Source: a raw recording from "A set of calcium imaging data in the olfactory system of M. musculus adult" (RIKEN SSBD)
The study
In vivo two-photon GCaMP imaging of the adult mouse olfactory system (sensory neuron cell bodies, their axon terminals in glomeruli, and mitral/tufted cells), comparing activity during nasal airflow and during odors.

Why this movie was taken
It is trial 1 at airflow rate 200 (probably mL/min) in field posterior1, one of a series repeating the field at several rates (50, 100, 200, 300 among those listed). It shows olfactory sensory neuron axon terminals in olfactory bulb glomeruli; the GCaMP variant and mouse line are not given. Both panels show the same 509 x 509 µm field, 1.99 µm per pixel. Left: fluorescence in gray, fixed contrast. Right: dF/F against the mean of 0-9 s: black no change, red +12%, yellow +32%, white +60% or more, blue -10%, cyan -20%. There are 104 frames, 0.429 s apart, from 0.0 to 44.2 s. Stimulus times are not recorded; onset near 13 s is inferred from sampled trials of the series, and the offset is unknown. A 3-frame running mean and 4 µm blur smooth the data; motion and bleaching are uncorrected. Sniffs cannot be resolved, and fast flicker or banding may be aliasing. The recording was not chosen for its content and may be uneventful.

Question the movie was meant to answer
Does fluorescence in the sensory neuron terminals change during nasal airflow at this rate and, if so, where and when?

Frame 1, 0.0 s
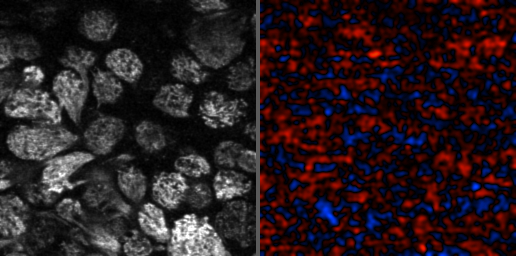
Olfactory sensory neurons send their axons from the nose to the olfactory bulb, where axons carrying the same odorant receptor generally converge on the same few glomeruli. Here those terminals form some thirty compact, mostly rounded glomeruli, many 60-90 µm across. Several taper into streaks that are probably incoming axon bundles. The mottled interior fits labelled terminals interwoven with unlabelled mitral, tufted and periglomerular dendrites, and the dark gaps probably hold juxtaglomerular cell bodies and vessels.

When spikes reach the terminals, calcium enters through voltage-gated channels, triggers glutamate release and brightens GCaMP. The signal therefore reports presynaptic input to each glomerulus. In other work, many sensory neurons also respond to mechanical force, so airflow without added odor could drive some glomeruli; the experiment asks which ones, and when.

For now the terminals appear to be at rest. The dF/F map shows weak, mixed fluctuations and horizontal bands that cross glomeruli and gaps alike, more like noise, motion or aliasing than input to particular glomeruli. One small glomerulus near the lower-left axon bundles sits slightly below its baseline mean, through either lower calcium or slight tissue movement. Resting brightness differs among glomeruli, but expression, axon density and depth could explain that as well as activity.

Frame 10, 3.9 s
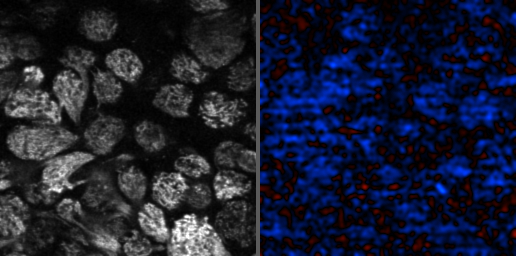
The sensory terminals remain in their resting range, drifting together rather than responding glomerulus by glomerulus. From about 0.9 to 1.7 s most of the field sits a few percent above the baseline mean. It passes through it near 2.6 s and lies slightly below it by 3.4-3.9 s, mostly within about 10%. The dip is clearer over several glomeruli than in the wide central gap, so some of it may be real: breathing-driven input in many axons could wax and wane, or presynaptic inhibition by periglomerular cells could briefly limit calcium entry. A small focus shift, bleaching or aliased breathing would look much the same, and the dip also spills across glomerular borders.

Two neighbouring bright glomeruli in the lower centre rise slightly more than the rest at 1.3-1.7 s, then lose most of that rise, perhaps through spontaneous firing. The low patch near the lower-left axon bundles has also faded, so it was a passing fluctuation. This drift sets the size that an airflow response must exceed.

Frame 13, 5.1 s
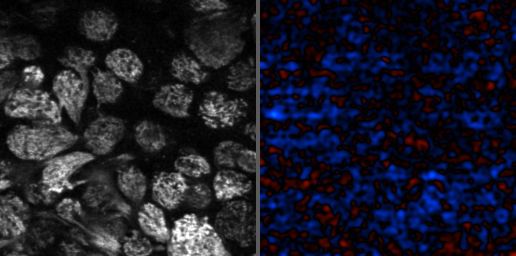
The sensory terminals climb back toward their resting level, with no sign yet of an airflow response. The shallow dip persists at 4.3 s, lightens by 4.7 s and has mostly broken up into weak, mixed fluctuations by 5.1 s. At 4.3 s it roughly matches the outlines of a coarsely mottled glomerulus on the right and the small round one near the centre. This slightly favours a real fall in terminal calcium, perhaps as breathing-driven input or presynaptic inhibition varied. A focus shift remains possible, because it would also dim bright glomeruli more visibly than the dark gaps.

As the small central glomerulus recovers, its upper-left side is still low at 4.7 s while its lower-right edge starts to rise, and that edge stands out weakly at 5.1 s. Opposite changes on two sides suggest slight tissue movement more than axon firing. The low streak remaining along the left edge is a horizontal band, so it is also weak evidence for reduced input.

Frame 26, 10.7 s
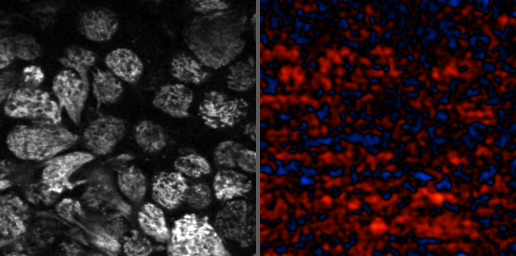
The sensory terminals shift together from around their baseline mean to slightly above it, probably before the airflow begins. Weak, mixed fluctuations persist through 6.9 s, small rises appear across the left and centre by 7.7 s, and much of the field is raised by 9.0-10.7 s, mostly by no more than about 10%.

By 10.7 s some of the rise roughly matches individual glomeruli, including the small bright one at upper left and the coarsely mottled ones at right, while the large dim glomerulus at upper right hardly changes. Slightly stronger breathing-driven firing, or less presynaptic inhibition, could therefore be raising terminal calcium. But the rise also crosses gaps in horizontal bands, and its strongest spots lie beside glomeruli or at their borders, where slight movement or low baseline signal can inflate dF/F.

A brief low strip at 7.7 s follows glomerular edges and is gone by 9.0 s, which favours movement over inhibition. The rise is gradual and about as small as the earlier drift, so it is not yet evidence of an airflow response.

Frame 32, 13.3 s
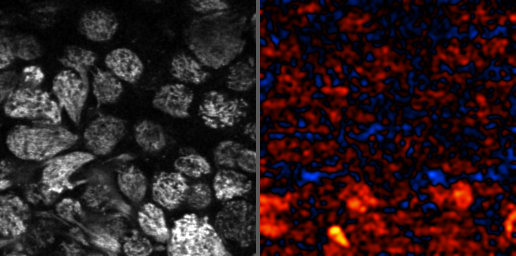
Selected sensory axons now appear to start driving their glomeruli. The earlier diffuse rise fades into mixed fluctuations by 12.0-12.4 s. Then, between 12.9 and 13.3 s, GCaMP signal jumps in several distinct glomeruli: the dim one below the bright curved glomerulus, the small dim one between two bright glomeruli at lower right, and the one at the lower-left edge. A compact site beside the lower-left axon bundles rises most, to about 30%, and another rises at the lower-right edge.

The rise is faster, larger and better matched to glomeruli than the earlier drift, so calcium entry with incoming spikes is more likely than movement. It fits airflow near the inferred onset, acting through force on the sensory neurons or trace odor, which this trial cannot separate.

The large bright lower glomerulus barely changes, so input looks selective, although dim glomeruli yield larger dF/F. The upper glomeruli remain near baseline, but line-by-line scanning may have caught the onset only in the lower rows.

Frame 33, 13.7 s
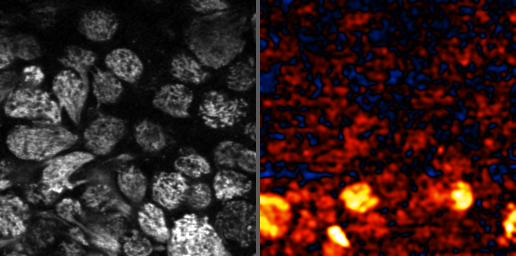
The axons serving the same few glomeruli are now driven much harder, and calcium in their terminals keeps climbing. The dim glomerulus below the bright curved one and the small one at lower right go from roughly 10-15% to about 30-50% above baseline, the compact site beside the axon bundles approaches or exceeds 60% at its centre, and the glomeruli at the lower-left and lower-right edges also strengthen. The signal fills glomerular outlines and stops sharply at their borders, as expected when axons sharing a receptor fire together. The steady climb probably combines calcium and GCaMP build-up over spikes with the running mean, which blurs a sudden onset.

The upper glomeruli still stay within their earlier drift a full frame later, which weakens my suggestion that scan timing hid their onset. The lower-left glomerulus is fairly bright at rest, so low baseline alone does not explain the pattern. Its rise is uneven, stronger along its upper rim and lower part, perhaps because responsive axons or tissue depth vary within it.

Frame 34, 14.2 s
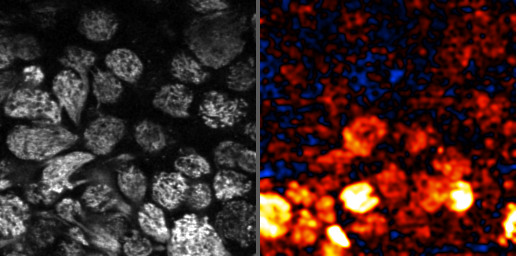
More sensory axon populations now join the response, while those that led it keep accumulating terminal calcium. The dim glomerulus below the bright curved one and the small lower-right one reach or pass 60%, where the dF/F display saturates, but their unclipped fluorescence is still climbing; the lower-left one reaches about 40-55%. A round mid-field glomerulus rises to roughly 10-20%, with weaker rises in the small central one, the tapered one at lower centre, the bright mottled one at lower right and two small ones near the axon bundles.

The weaker rises follow individual glomeruli, and near-baseline tissue separates several from the strongest responders, so scattered light or movement is less likely than added input. These axons were probably driven more weakly or later, perhaps because their receptors differ in sensitivity to force or trace odor. The mid-field glomerulus rises less at its core, perhaps because it has fewer responsive terminals there. Most upper glomeruli still show no clear response.

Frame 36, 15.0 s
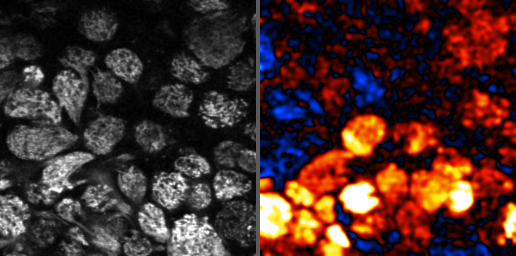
Recruitment of sensory axons keeps widening, while a few neighbouring glomeruli begin to lose signal. The mid-field glomerulus climbs to about 20-40%, the tapered and bright mottled lower-right ones to just over 20%, and the small central one to about 10%, or 25% at its strongest part. The bright curved glomerulus now fills its outline at about 12%, and the large dim upper-right one and a coarsely mottled one below it rise weakly. These slower rises probably reflect weaker drive or fewer responsive axons. The first responders have stopped climbing or nearly so, as drive and adaptation begin to balance.

The mid-field glomerulus's core has filled in, so sparse responsive terminals there no longer explain its earlier lag well. Its lower-left crescent is now strongest, perhaps where another axon population overlaps.

A dim glomerulus cut by the left edge, the mottled left one and a dim upper-centre one sink about 4-7% below baseline, and the large elongated left one begins to follow. Reduced resting or breathing-driven firing could lower their calcium. Presynaptic inhibition from neighbours is also possible, although in other work GABA-B control of these terminals is largely confined within each glomerulus (PMC7335155). The dips are still within the earlier drift, so movement remains possible.

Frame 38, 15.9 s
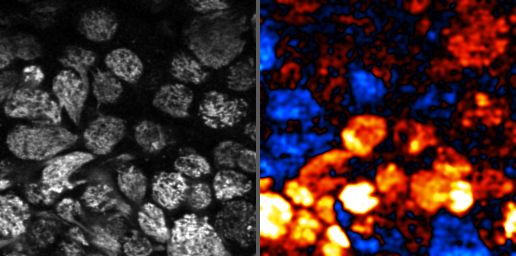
Calcium input now diverges: the strongest sensory axons hold most of their response while a separate set of glomeruli falls below rest. The dips in the left-edge, mottled left and dim upper-centre glomeruli deepen to about 8-11%, and the elongated left one reaches about 6%. The large bright lower glomerulus, which barely responded, joins them, and a mottled one at right of centre starts to dip.

These dips now fill glomerular outlines and end sharply against the still-raised curved glomerulus, so I now favour a real fall in terminal calcium over drift, though a focus shift could still contribute. Airflow may reduce those axons' resting or breathing-driven firing. In other work, GABA released by periglomerular cells also acts on presynaptic GABA-B receptors to limit calcium entry (PMC13223235), but mainly within the glomerulus that is driven (PMC7335155). These glomeruli show no rise of their own to trigger such inhibition.

The leading glomeruli stay clipped or nearly so in dF/F, but their fluorescence has started to slip from its peak. The mid-field and small central ones ease slightly, and the elongated lower-centre one loses its weak rise, perhaps through adaptation. The large dim upper-right glomerulus stays raised.

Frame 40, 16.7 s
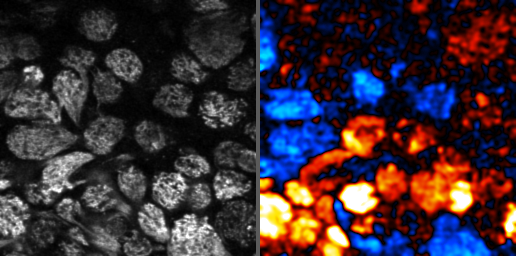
Suppressed glomeruli lose more signal while the excited ones start to soften, so net calcium in the axon terminals is sliding down in both groups. The mottled glomerulus above the elongated left one and the dim upper-centre one sink over both frames to roughly 12-15% below rest, and the mottled one right of centre now fills its outline at about 10% below. These dips exceed the earlier drift, while the bright oval beside the upper-centre glomerulus stays near baseline. A uniform focus shift or bleaching therefore explains them poorly. Slow GABA-B presynaptic inhibition or reduced axon firing fits better, and this movie cannot choose between them.

The large dim upper-right glomerulus weakens, and the mid-field one fades at its core while its lower-left crescent persists, which supports a separate or more strongly driven axon population there. The strongest responders remain near saturation, though the small lower-right one shows less saturated area, perhaps as its axons begin to adapt.

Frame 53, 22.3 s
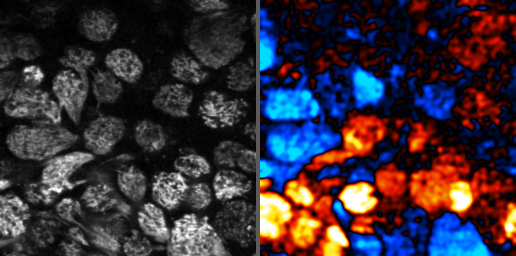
The sensory axons settle into a sustained response: strongly driven glomeruli keep receiving input for about nine seconds after onset, while the suppressed set sinks further. GCaMP usually decays within a second or two, so the plateau implies continued firing and suggests the airflow is still on. The clipped dF/F display hides a partial adaptation: in unclipped fluorescence the first responders peaked near 15 s and now hold about 70-80% of that rise, most of the loss coming in the first few seconds. Two small lower-left glomeruli behave differently and stay at or near their highest level, so their axons adapt little.

The dim left-edge glomerulus and the dim upper-centre one fall to about 20% below rest, the limit of the display, and the mottled left one to about 16%, with the elongated left and large bright lower ones close behind near 13%. The one right of centre stays 7-10% below. The set bottoms out several seconds after the excited glomeruli peaked. This slow, unequal decline fits a lasting reduction in resting input better than direct feedback from the excited glomeruli, though slow focus drift could add to it. The curved glomerulus now keeps its rise mainly along its upper rim, where slight movement could contribute.

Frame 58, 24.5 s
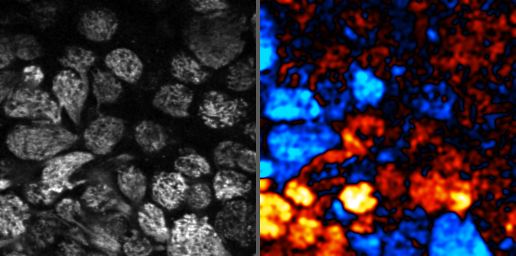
The driven sensory axons appear to lose their input near the end of this interval, so terminal calcium starts to fall across the excited glomeruli. Through 23.2 s the strongest mostly hold, while the small central glomerulus eases gradually; by 23.6 s the small lower-right one, the lower-right edge and the compact site beside the axon bundles are already slipping. By 24.5 s the small lower-right glomerulus has lost nearly all its saturated area, the lower-right edge falls to roughly 13%, and the compact site drops to about 20%. The tapered and bright mottled glomeruli weaken too. Two small lower-left glomeruli near the bundles lose less, keeping about four-fifths of their rise.

Such a near-synchronous drop in strong and moderate responders fits airflow ending at about 23-24 s better than separate adaptation, though the offset is unrecorded. GCaMP decay and the running mean would soften an abrupt stop.

The suppressed glomeruli do not yet recover: the left and upper-centre ones stay about 15-20% below rest. Slowly returning resting firing could keep them low after the drive ends, but bleaching or focus drift could also hold them.

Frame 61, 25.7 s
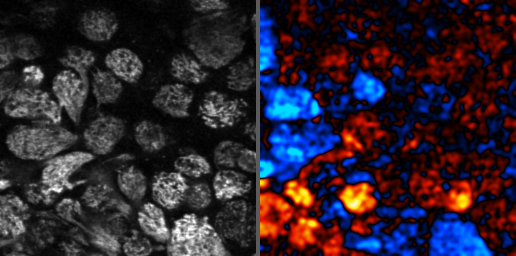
The sensory axons are withdrawing their drive, and calcium in most excited terminals is clearing together. The dim glomerulus below the curved one drops to roughly 25-40%, the lower-left one from about 30% to 12%, and the compact site beside the axon bundles to under 10%. The bright mottled lower-right one roughly halves, and the tapered one nearly reaches baseline. This smooth fall over more than a second fits calcium extrusion and GCaMP unbinding after airflow stops. The small lower-right glomerulus, the mid-field crescent and, most clearly, two small lower-left glomeruli near the bundles decline more slowly, perhaps because some firing persists there.

The suppressed set now begins to recover unevenly. The right-of-centre glomerulus has largely returned toward baseline, and the upper-centre, elongated left and large bright lower ones become shallower, while the mottled left one stays near 15% below. Bleaching cannot reverse, so it does not explain the recovering dips. Presynaptic inhibition lifting or resting firing returning would fit, although refocusing tissue could contribute.

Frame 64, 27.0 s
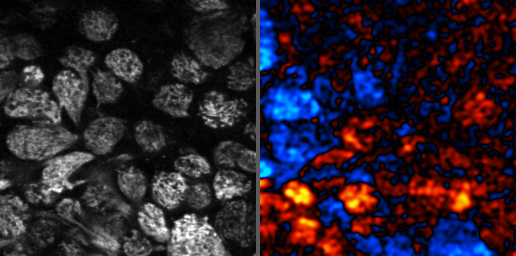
The sensory axons are returning toward rest from both directions, but some excited terminals now recover more slowly than in the first second of the fall. The dim glomerulus below the curved one eases to about 20%, and the compact site beside the axon bundles and the lower-left glomerulus are nearly back, at about 6%. Two small lower-left glomeruli near the bundles barely decline, one holding about 25%, or 35% at its brightest, and the other about 17%; the small lower-right one also stays near 19%. This tail is long for GCaMP decay alone, so some axons probably keep firing, or their terminals clear calcium slowly; lingering trace odor is one possible cause.

The suppressed glomeruli become shallower over successive frames, the large bright lower one most and the mottled left one least. Their gradual return fits lifting presynaptic inhibition or returning resting input.

The coarsely mottled glomerulus at right climbs to about 6%, perhaps as rebound firing, though this is within the earlier drift. The raised strip in the bright mottled lower-right glomerulus runs horizontally across the gap to its neighbour, so movement or aliasing is likelier than renewed input.

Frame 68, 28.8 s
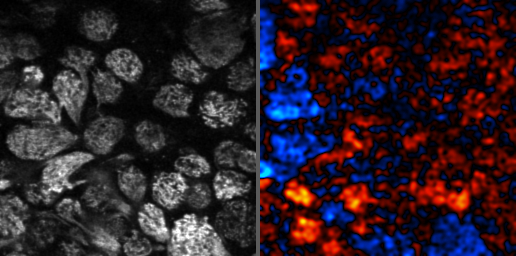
The sensory axons continue a slow, unequal return toward rest. The two small lower-left glomeruli near the axon bundles still hold about 15-18%, more than 25% at their brightest, and the small lower-right glomerulus and the dim one below the curved one slip to about 12-14%. The compact site that responded first and most strongly beside the bundles stays near 6%, so response strength does not predict the tail. A tail about five seconds after the fall began outlasts usual GCaMP decay, so weak afterdischarge or lingering trace odor seems likely, although slow calcium clearance could add to it. The mid-field crescent and the curved rim barely change.

The upper-centre glomerulus is nearly back to baseline, the elongated left one barely changes at about 5% below, and the mottled left one climbs to about 8% below, lowest along its lower part. Presynaptic inhibition or reduced firing may be lifting at different rates; bleaching or focus could hold some terminals low.

The coarsely mottled right glomerulus stays within the earlier drift, so rebound firing is not supported. The remaining signal in the bright mottled lower-right one now follows its outline better, so some input there is more plausible than I suggested.

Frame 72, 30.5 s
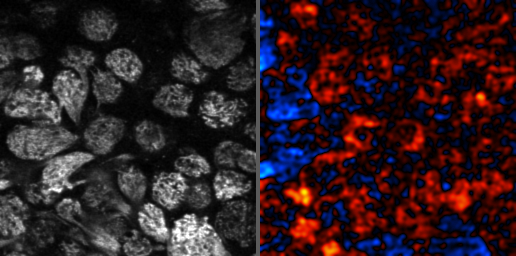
The sensory axons are nearly back to resting input, with the excited and suppressed groups converging from opposite sides. The dim glomerulus below the curved one breaks up from roughly 12% to near 6%, and the small lower-right one holds about 12%. The two small lower-left glomeruli near the axon bundles shrink only slightly, to about 13-17%, and one keeps a core near 27%, so its axons probably still fire, or clear calcium unusually slowly.

The mottled left glomerulus is now about 5% below baseline, the elongated left one is low mainly along its lower edge, and the large bright lower one has mostly recovered; the dim left-edge glomerulus lags at about 8% below. Lifting presynaptic inhibition or returning axon firing fits, but a slight rise across the upper field, including the tapered glomerulus beside the mottled left one, could add to it through drift or focus.

The mid-field and small central glomeruli now stay raised mainly at their rims. Changing focus could expose more of each edge, which weakens my suggestion of a separate axon population in the mid-field crescent.

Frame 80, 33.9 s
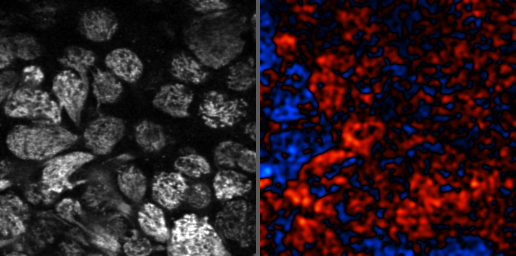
The sensory axons finish most of their return toward rest, and the last strong afterdischarge fades. The two small lower-left glomeruli near the axon bundles ease steadily from about 13-17% to 8-9%, their terminals probably firing less or slowly clearing calcium. The small lower-right glomerulus slips to about 7%, and the small central one loses its raised rim. No glomerulus shows a new response above the earlier drift.

Recovery from below slows. The mottled left glomerulus lightens only slightly, to about 3% below, the elongated left one stays weakly low over much of its area, and the dim left-edge one is still about 5% below. A strip of the large bright lower one is also weakly low, although as a whole it is near baseline. Resting firing may still be returning there, but bleaching or drift suffices for dips this small.

The curved glomerulus keeps a raised upper rim, with a thin low strip beneath its tapering end. Opposite changes across one structure favour slight tissue displacement over sustained axon firing. The mid-field glomerulus stays raised but flickers between a filled patch and a ring, so its residual input is uncertain.

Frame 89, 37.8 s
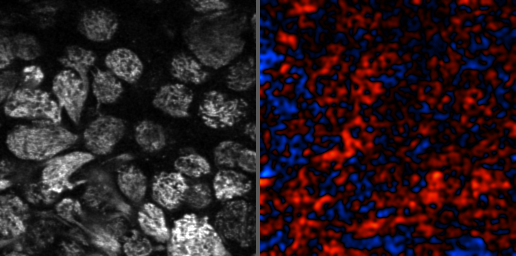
The sensory axons end their after-response, and both groups of glomeruli blend into the small fluctuations seen before airflow. The two small lower-left glomeruli near the axon bundles stay within about 6-11% until 36.9 s, then are near 5% by 37.8 s, as expected if their terminals stop firing or finish clearing calcium. The mid-field glomerulus loses its ring but keeps its lower-left crescent, near 10%, through 37.8 s. That part also led during airflow, so a more responsive axon subset there regains some support, though focus remains possible.

The mottled and elongated left glomeruli become shallower and patchy by 37.8 s, about 14 s after the probable offset, while the dim left-edge one is still about 5% below. GABA-B inhibition usually fades within a second or so, so it fits this tail poorly; slowly returning resting firing or focus drift fits better.

The lower-right rise at 36.0-36.9 s runs horizontally across several glomeruli and then breaks up, so movement or aliasing is likelier than renewed input.

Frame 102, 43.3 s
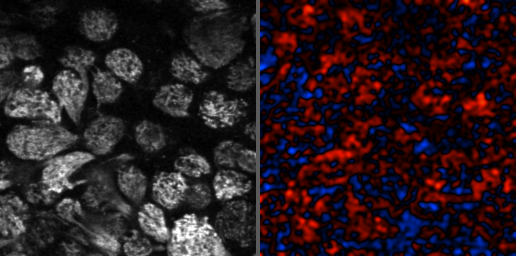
The sensory axons stay at rest, with no input that stands clear of the pre-airflow drift. A spot at the edge of the lower of the two small glomeruli near the axon bundles flickers to about 15% at 38.6-39.5 s and is lost in the background by 40.3 s. A flicker this small and brief need not be firing.

The mottled and elongated left glomeruli keep shallow low patches until about 41.6 s, then become mixed by 43.3 s. Their return rules out bleaching as the main cause of the earlier fall and fits resting input coming back, although focus drift remains possible.

The bright mottled lower-right glomerulus and its neighbour brighten, fade and brighten again within a few seconds, so breathing-driven input or movement is likelier than a new response. The curved glomerulus still has its raised upper rim, about 20 s after the probable offset, which further favours slight displacement over firing there. At this rate, then, airflow appears to drive some receptor populations reversibly while others fall.

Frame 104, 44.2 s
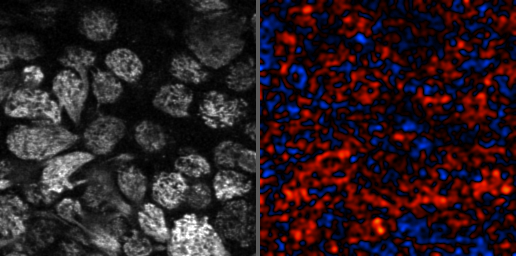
The sensory axons end the recording near rest, with no glomerulus showing input that clearly exceeds the pre-airflow drift. A weak rise strengthens across the lower field by 44.2 s, but it runs as a horizontal band through glomeruli and the gaps between them, so movement or aliased breathing is likelier than firing in one receptor population. The small bright upper-left glomerulus dims mainly around its rim, which also suggests slight displacement rather than presynaptic inhibition.

A small spot between the axon bundles and the elongated lower-centre glomerulus brightens. It lies well away from the compact site that responded most strongly to airflow, which stays at baseline, and a spot there also flickered before airflow, so it is better read as noise or movement than as afterdischarge. The bright mottled lower-right glomerulus is raised only about 5%, within the drift, so it gives no clear sign of renewed input. The mottled and elongated left glomeruli remain mixed around baseline, so their fall during the probable airflow was reversible.

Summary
Olfactory sensory axons, generally grouped by receptor, bring spikes to glomeruli. Calcium enters their terminals, triggers transmitter release and brightens GCaMP. Until about 12.4 s the terminals showed only weak shared drift. At 12.9-13.3 s a few lower-field glomeruli were driven abruptly, and several passed 60% by 14.2 s. More joined through 15.0 s, mostly at 10-40%. The first responders peaked near 15 s, then adapted to a plateau at about 70-80% of that peak. From 15.0 s another set fell, reaching about 13-20% below baseline by 22.3 s; the dim upper-centre glomerulus and one cut by the left edge fell furthest. Drive began to fail at 23.2-23.6 s and collapsed by about 25 s. Most excited terminals neared rest by about 34 s, and the suppressed set was close to baseline by about 43 s.

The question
Yes: terminal fluorescence changes selectively during the probable airflow. Rises begin at 12.9-13.3 s, are clear at 13.7 s and are sustained at 22.3 s, mainly in lower glomeruli. Falls fill the left-edge, mottled and elongated left, upper-centre and large bright lower glomeruli at 22.3 s. Recovery is under way at 28.8 s, and 44.2 s shows mostly mixed fluctuations.

Two other trials at this rate give nearly the same map, the same onset within a frame and a collapse at 24-25 s, so the main pattern is repeatable. The dip right of centre is an exception, as it is essentially absent in both. Whole-field displacement is under 0.5 µm here, too small to produce the pattern, though focus is not measured. Stimulus times are unrecorded and dF/F clips the peaks. The movie does not show whether force, trace odor or altered breathing is the cause.

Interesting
1. Two small lower-left glomeruli lag the first responders at 13.7 s, adapt little by 22.3 s and outlast most others at 28.8 s. They also fall later than the first responders in both repeats, though less so than here. Their axons may have slower transduction or respond to lingering odor. I am confident of the timing, less of the cause. Repeated trials with filtered air and faster imaging would test this.

2. Whole glomeruli fall below baseline beside excited ones, lagging them by 2-3 s, then recover over 5-15 s; in both repeats some recover even more slowly. Resting or breathing-driven firing may decrease. Presynaptic GABA-B inhibition fits less well: it is thought to act largely within a driven glomerulus (PMC7335155), and in one trial at rate 50 the falls persisted after the excited glomeruli had already dropped to or below baseline, although that trial also drifted downward. I am fairly confident the fall is real. A calcium-insensitive reference signal would test focus drift, GABA-B block would test inhibition, and recording the sensory neurons would test firing.

3. The mid-field glomerulus responds unevenly, with its lower-left crescent strongest from 14.2 s and still raised at 28.8 s. It could contain axons of differing sensitivity or overlap a neighbour. Confidence is low because focus could mimic this. Motion-corrected volume imaging and receptor-specific labelling would help.

